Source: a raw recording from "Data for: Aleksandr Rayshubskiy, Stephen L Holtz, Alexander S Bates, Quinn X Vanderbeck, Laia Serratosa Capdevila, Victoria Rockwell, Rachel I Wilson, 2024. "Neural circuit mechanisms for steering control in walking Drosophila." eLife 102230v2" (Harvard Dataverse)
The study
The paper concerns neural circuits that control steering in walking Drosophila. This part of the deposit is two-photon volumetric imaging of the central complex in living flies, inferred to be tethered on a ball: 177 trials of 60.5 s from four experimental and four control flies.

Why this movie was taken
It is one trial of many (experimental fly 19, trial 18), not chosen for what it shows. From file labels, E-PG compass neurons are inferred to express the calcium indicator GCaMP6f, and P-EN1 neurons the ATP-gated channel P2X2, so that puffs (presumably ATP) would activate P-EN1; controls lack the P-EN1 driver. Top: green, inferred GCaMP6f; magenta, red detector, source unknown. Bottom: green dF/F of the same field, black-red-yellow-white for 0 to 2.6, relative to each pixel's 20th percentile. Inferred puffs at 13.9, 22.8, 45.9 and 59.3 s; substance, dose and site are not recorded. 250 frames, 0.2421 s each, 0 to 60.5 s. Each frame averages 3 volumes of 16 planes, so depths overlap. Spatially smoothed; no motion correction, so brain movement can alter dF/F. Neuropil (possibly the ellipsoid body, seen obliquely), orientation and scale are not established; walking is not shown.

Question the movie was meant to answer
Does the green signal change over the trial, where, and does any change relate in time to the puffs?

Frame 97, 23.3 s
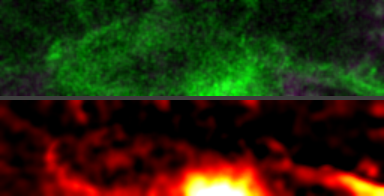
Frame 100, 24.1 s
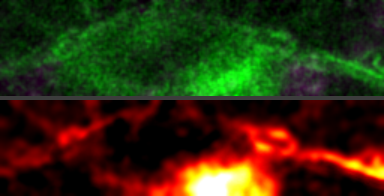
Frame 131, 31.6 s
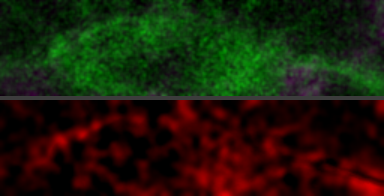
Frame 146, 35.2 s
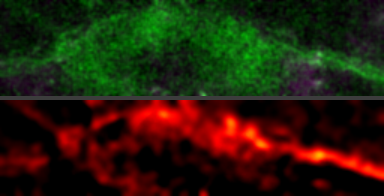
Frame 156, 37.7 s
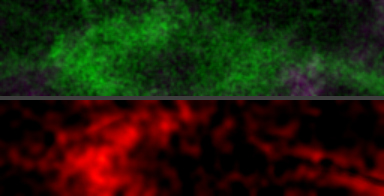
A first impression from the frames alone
Puffs are followed by a bump at one fixed sector, whatever the starting position. The E-PG peak is in the far flank at 22.4 s and across the arch's top at 44.9 s. After each puff it is in the same lower near flank (23.3 s; 46.4 to 46.7 s), with no intermediate position seen. P-EN1 neurons are usually thought to move the existing bump by an offset, so uniform P-EN1 drive should give an end point that depends on the start. A common end point suggests the puff imposes a position, perhaps because ATP reaches P-EN1 cells of only a few glomeruli. A bump entering from the cropped part of the ring could mimic this.

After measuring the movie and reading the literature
Puffs send compass bump to one ring sector
After 15 of 15 puffs in four trials of three flies, activity in the fly's internal compass was strongest in the same part of the ring about a second later, largely regardless of where it had been, as the source paper's Methods already say.

Compass (E-PG) neurons carry a bump of activity that stands for heading, and P-EN1 neurons normally push it around the ring. The first reader saw two puffs leave the bump in one place from different starts, and proposed that the puff imposes a position.

Some tests could not be run: moving the pipette, counting glomeruli reached, relating jumps to walking, seeing the cropped bottom of the ring, and using all 177 trials.

What is seen is firm. In 15 of 15 puffs, in four trials of three experimental flies, the peak lies in one sector per movie about a second later. Away from puffs that sector holds the peak 3-21% of the time. In the main movie, maps before puffs do not match (r = 0.01) and maps after do (r = 0.85; best shifted timing 0.23).

Several measurements narrow this. At 59.3 s the sector was already weakly leading, and at 13.9 s it led in the last frame before the pulse, so 13 of 15 starts are clearly elsewhere. Fly 23 started from the same place twice. In fly 19 the end point keeps a small trace of its start: left starts end 16-18 px further left (p = 0.017, post hoc; p = 0.42 in the earliest window). In fly19 trial 15 the peak later appears on the far side of the cropped arc, so fast travel through it is possible. One frame shows old and new peaks together, which favours a jump there. The single control movie has no consistent response, but its base rate in that sector is 43% and the region rises after 2 of 8 puffs.

Could processing have made it? Depth averaging and the crop blur where the end point is, and pool several positions into the edge sector; the crop could also hide travel. Three-volume averaging limits timing to 0.24 s. No motion correction was applied, and red rises up to 9% at one puff. None would create a sector-wide dF/F of 2-6 after every puff in experimental flies only.

The likely cause is local ATP drive of a restricted set of P-EN1 cells; that restriction is inferred. A fixed angular shift is rejected in flies 19 and 17, though a complete reset is not proven.

The nearest paper is the source itself: its Methods state that the bump tended to jump to the same location in every trial, and that puffs were timed by hand to enlarge jumps. What remains is a count and a tentative start dependence in one fly. The finding is real, and ordinary.

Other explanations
1. Fixed angular shift: in fly19 trial 15, starts at 98, 202, 82, 218 and 218 deg all end at -38 deg; in fly 17, starts from about 38 to 128 deg all end at -52 deg. Rejected there (0.03); untested in fly 23.
2. Partial pull, not full reset: supported only by the 16-18 px dependence on start in fly 19; no such ordering is visible in fly 17, whose starts are narrower. Left-over old signal is unlikely in the later windows, but crop and few puffs remain (0.2).
3. Fast rotation through the cropped bottom: after several puffs in fly19 trial 15 the peak later turns up at 202-217 deg on the far side, so bumps may well use that hidden arc. It could hide a sweep (0.15) but not explain the common end.
4. Movement, dye or pressure: red rises 0.9-2.4% here but 3.3% and 9.1% at two fly19 trial 15 puffs and up to 3.5% in fly 17; fly 23 shifts 0.8 px in x. Too small for dF/F of 2-6 in one sector (0.02).
5. Favoured resting sector: base rates 0.03-0.21 away from puffs against 15 of 15 (0.02). The control's own rate is 0.43, and its target region rises within 2 s after 2 of 8 puffs (12.9, 49.0 s), consistent with coincidence.
6. Timing by the experimenter (Methods): biases starts, not the common end.
7. The fly turns to one heading: onset within about two frames; walking not shown (0.03).

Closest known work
PMC12279373 (opened; nearest): same experiment, states the common end point in words. Left over here: counts, end point against start, and the small start dependence in fly 19. PMC9286743 (opened, passages): describes Kim et al. 2017, in which local optogenetic stimulation of compass cells makes the bump jump to the stimulated place, and a model in which near bumps shift while far ones re-emerge; drives compass cells, not P-EN1. PMC5440168 (opened, passages): P-EN to E-PG functional connection with light on dissected brains; no local reset in passages read. PMC10881397 (opened, passages): ATP and P2X2 in the bridge for PFL2 cells. PMC10881393 (opened, passages): no P-EN1 puff found. Green et al. 2017 and 2019, the source of the method, could not be opened under ids recalled from memory, so what they say is unchecked.

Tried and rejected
Fixed shift (rejected in flies 19 and 17). Motion, red bleed, saturation. Chance timing and base rate. Driverless control. No-puff baseline fly19 trial 11: no tissue. Path test: only one clear two-peak frame, limited by crop and 0.24 s frames. My first draft said the end was independent of start and that all four starts here were elsewhere; a check narrowed both.

